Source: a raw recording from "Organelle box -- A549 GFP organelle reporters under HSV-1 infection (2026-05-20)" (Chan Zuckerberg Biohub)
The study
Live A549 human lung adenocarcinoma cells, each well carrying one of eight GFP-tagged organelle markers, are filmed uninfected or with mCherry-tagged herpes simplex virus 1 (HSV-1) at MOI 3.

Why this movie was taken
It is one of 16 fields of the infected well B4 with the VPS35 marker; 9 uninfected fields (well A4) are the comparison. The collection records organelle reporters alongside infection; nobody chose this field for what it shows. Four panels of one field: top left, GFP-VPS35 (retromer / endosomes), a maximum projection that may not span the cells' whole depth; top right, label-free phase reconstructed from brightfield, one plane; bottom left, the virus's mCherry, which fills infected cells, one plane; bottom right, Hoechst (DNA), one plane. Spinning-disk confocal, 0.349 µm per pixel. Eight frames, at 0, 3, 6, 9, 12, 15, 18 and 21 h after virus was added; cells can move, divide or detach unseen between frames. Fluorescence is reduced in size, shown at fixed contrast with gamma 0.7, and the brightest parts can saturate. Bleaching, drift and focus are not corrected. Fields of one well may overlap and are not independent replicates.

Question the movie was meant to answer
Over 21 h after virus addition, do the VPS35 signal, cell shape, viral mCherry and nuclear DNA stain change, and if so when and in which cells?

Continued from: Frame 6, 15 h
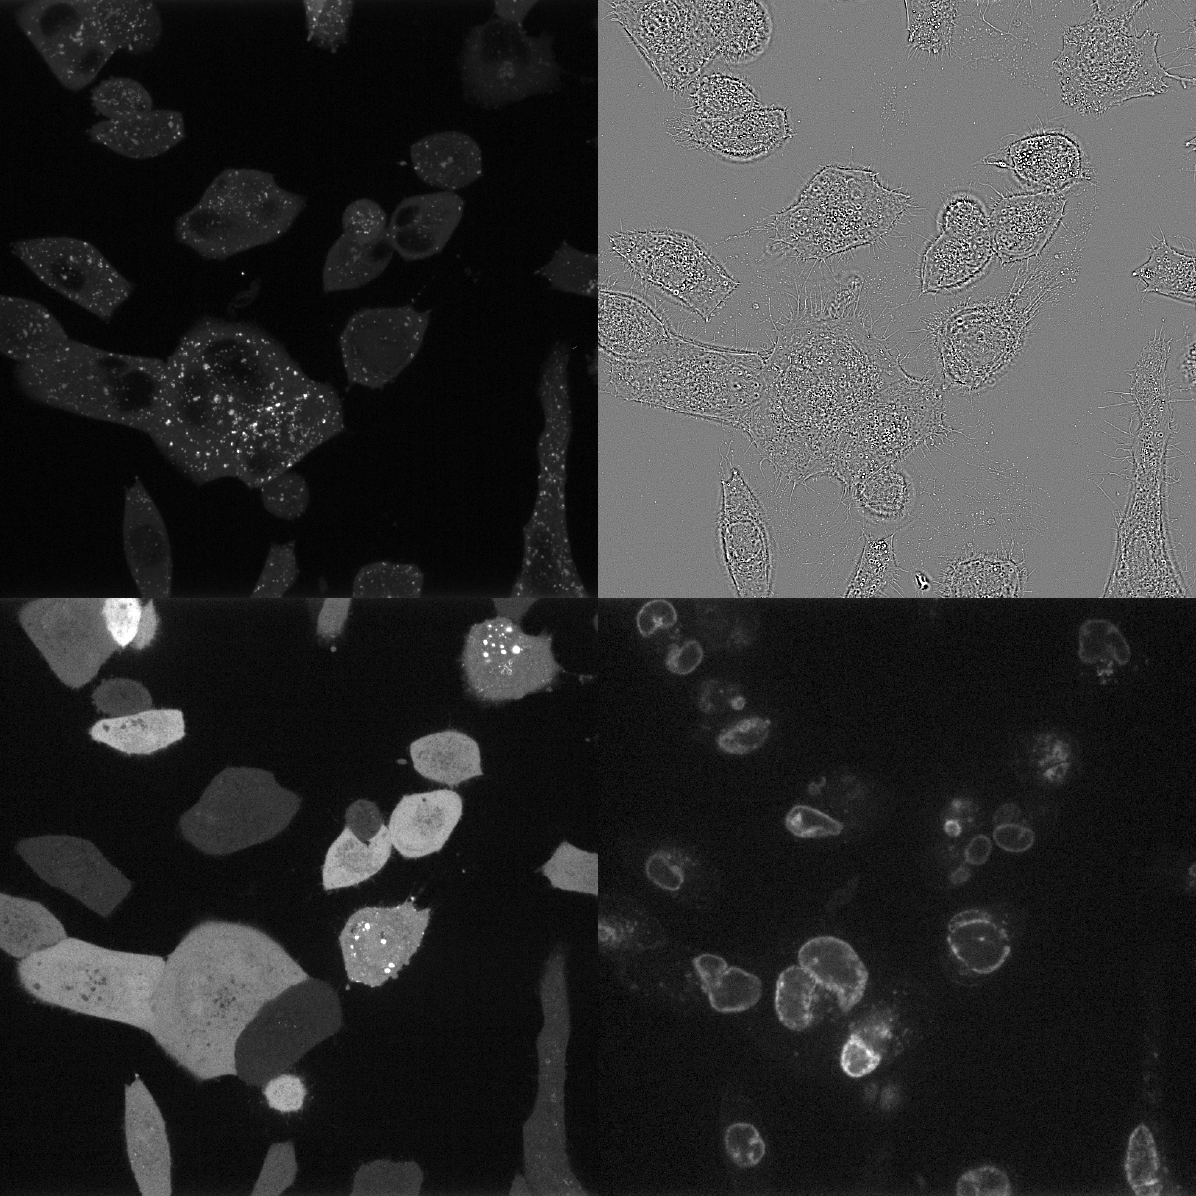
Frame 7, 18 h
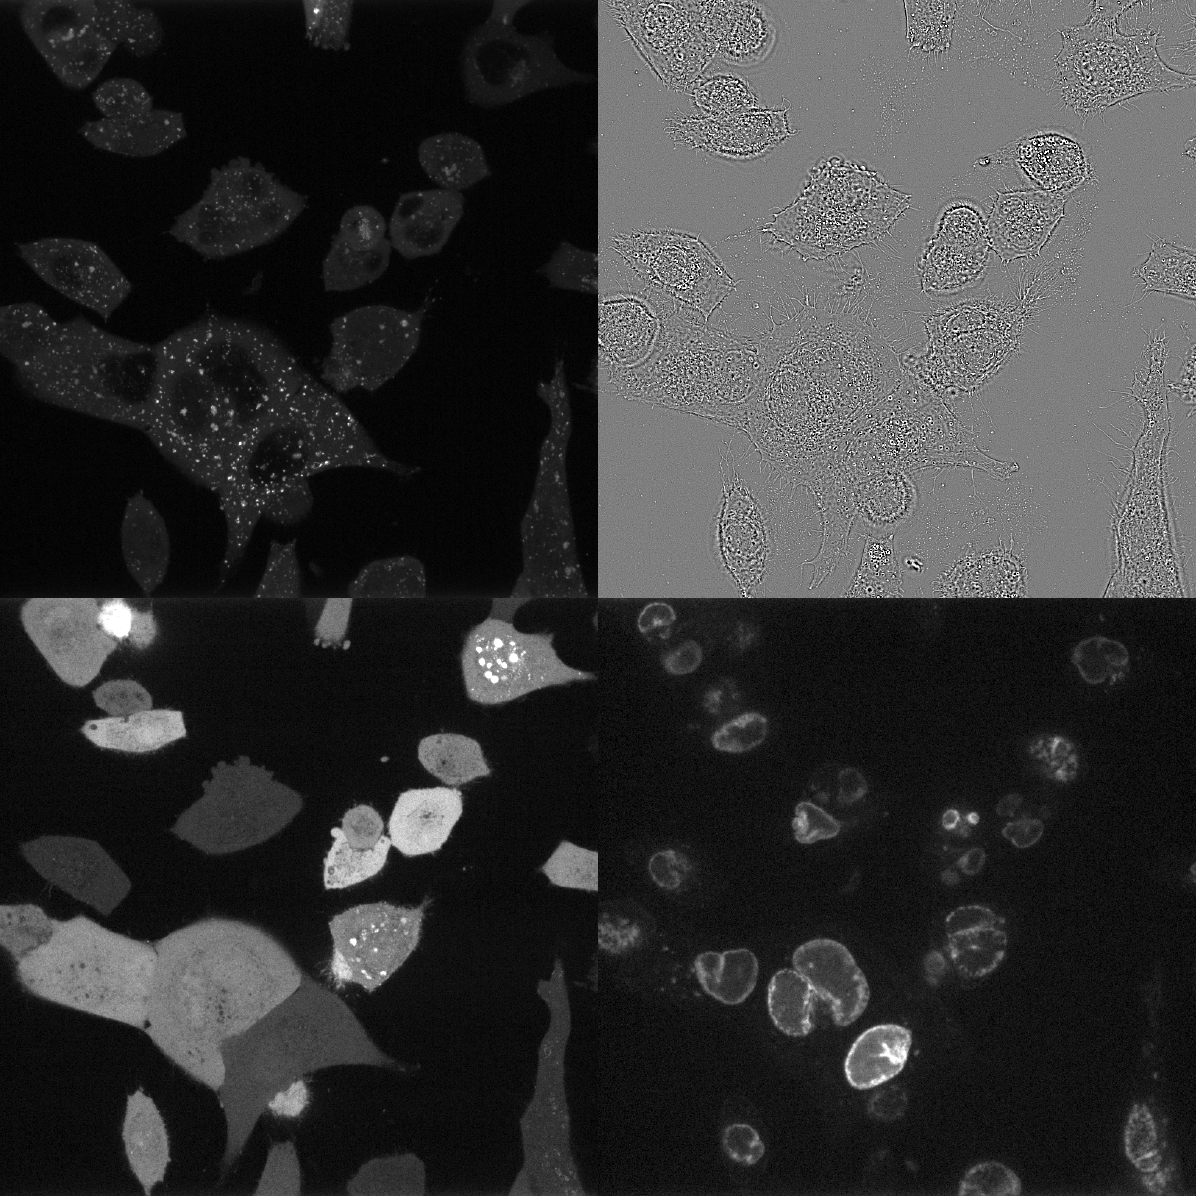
The late-infected neighbour of the bright-VPS35 cell is remodelling fastest, even though its viral reporter is still under half that of the bright-VPS35 cell. It has doubled its spread area, to about 2,000 µm², changing from a compact block into a broad cell with two pointed processes, so it still has working adhesion and cytoskeleton. Its nucleus has opened into a large oval with a bright DNA rim and an internal clump. Flattening probably contributes, and growing replication compartments would also fit. VPS35 puncta now surround this nucleus and enter the processes, so retromer-bearing endosomes have dispersed as the cell spread.

Elsewhere mCherry keeps rising in the small cap cell of the central-right pair and in the upper-right cell, whose bright bodies within the nuclear outline enlarge. The bright-VPS35 cell is close to a plateau, and its edge with the left binucleate cell stays sharp, so these two have not fused either. The central-upper cell stays low yet blebs along one edge, suggesting local cortex detachment or early injury without high reporter.

A brighter lobe with its own faint nuclear profile now flanks the earliest strong mCherry cell, probably a separate cell, perhaps the overlapping neighbour suspected earlier.

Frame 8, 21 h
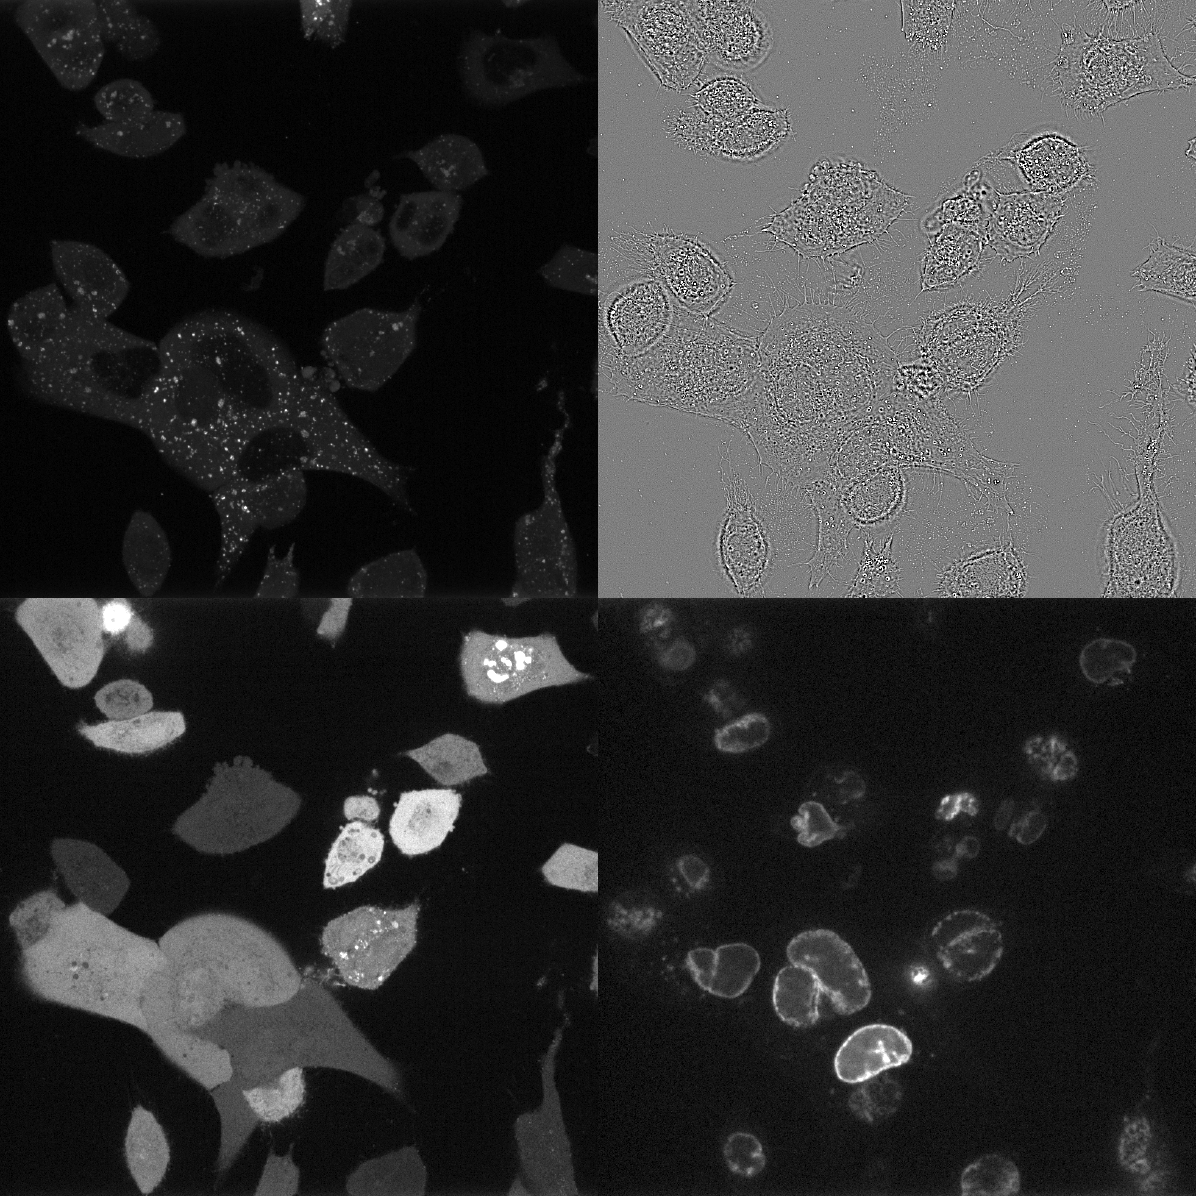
Infection is now ending in death for some small cells, while most neighbours survive. The lobe beside the earliest strong mCherry cell has collapsed into a granular remnant with condensed, bright DNA and VPS35-containing fragments, and its diffuse mCherry is nearly gone, as expected if its membrane ruptured. The adjoining cell stays intact, supporting the 18 h reading of two cells. The cap cell of the central-right pair also shrinks and breaks into blebs around clumped DNA, but keeps its mCherry, fitting apoptosis-like death before leakage. Its partner's mCherry-excluding vacuoles enlarge. At the right, a low-mCherry spindle cell pulls its body in and leaves a thin, beaded tail, so adhesion is failing there too.

The late-infected neighbour of the bright-VPS35 cell pushes further against or over it, with a sharp mCherry step still arguing against fusion. Its nucleus is now kidney-shaped, probably indented by the round cell below. In the upper-right cell the bright mCherry bodies enlarge and merge within the nuclear outline. The low-mCherry cells barely brighten, so infection remains asynchronous at 21 h.

VPS35 puncta persist in the bright-VPS35 cell despite advanced nuclear remodelling, so late infection does not require retromer to leave endosomes. Across the field they are nonetheless about a third sparser than at 0 h, whereas uninfected fields lose little.

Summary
Retromer sorts endosomal cargo while HSV-1 turns the nucleus over to viral replication. At 0 h the A549 cells lay flat in tight islands, with VPS35 on many puncta and in cytosol. By 3 h the sheet was splitting and contracting, with mCherry barely detectable in two places. By 6 h cells were separate and a few expressed mCherry clearly. By 9–12 h most were positive and many nuclei showed DNA rims around dark interiors, fitting replication compartments displacing host chromatin, as described in other cells (PMC6832731). The last clear holdouts turned positive by 15 h, probably from slow starts or local spread. Shape then diverged: some cells re-spread while others rounded again, and nuclear lobes swelled in the bright-VPS35 cell. At 21 h two small cells looked dead or dying, with clumped DNA; one had lost most diffuse mCherry. VPS35 puncta became sparser or fainter in most cells but persisted in the bright-VPS35 cell and its late-positive neighbour. Cell identities across the 0–6 h breakup are uncertain.

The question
Yes, all four readouts change, and comparison with uninfected fields ties most of it to the infected well. Shape changes first: cell cover falls from 63% of the field at 0 h to 50% at 3 h and about 30% from 9 h, while three uninfected fields keep spreading and dividing. mCherry is clear in a few cells at 6 h, in most by 9–12 h, and in former holdouts at 15 h; three spread or spindle-shaped cells stay low to 21 h. DNA rims appear from 6–9 h and are plain at 12–21 h, even in some weakly positive cells; they are not seen in uninfected nuclei. Overall Hoechst dimming occurs in both wells, so it is not specific. VPS35 puncta per cell area drop by about a third over 21 h, and by slightly more in two other infected fields, but by under a tenth in uninfected ones; their contrast with the cytosol also falls only in infected fields. Bleaching cannot explain that difference, though cell thickness and focus might contribute, and it is uneven between cells. There is one well per condition, so a well effect cannot be excluded.

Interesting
1. Nuclear remodelling is not proportional to mCherry. The late-positive neighbour has a bright DNA rim at 15 h despite weak reporter, and the central-upper cell does at 12 h. Reporter level may poorly measure viral stage. Moderate confidence; stain ICP8 and label viral DNA alongside mCherry.

2. Large mCherry bodies in the upper-right cell lie inside the nuclear outline from 15 h, then grow and merge; puncta in the earliest strong cell also lie over its nuclei, but that nucleus fills most of the cell. Viral assembly sites or aggregated tagged protein would fit; capsid-protein fusions can aggregate in nuclei (PMC3432071), but the tag here is not stated. The position is clear in one plane; the identity is a guess. Test with z-stacks and staining for capsid proteins and ICP8.

3. VPS35 puncta thin out without tracking mCherry: they also fade in the low-mCherry central-upper cell, yet persist in the bright-VPS35 cell at much higher reporter. Extra VPS35 lowered HSV-1 yield in other work (PMC8066283), so marker level could itself matter. Low confidence; test with endogenous VPS35 and EEA1 staining sorted by viral stage.

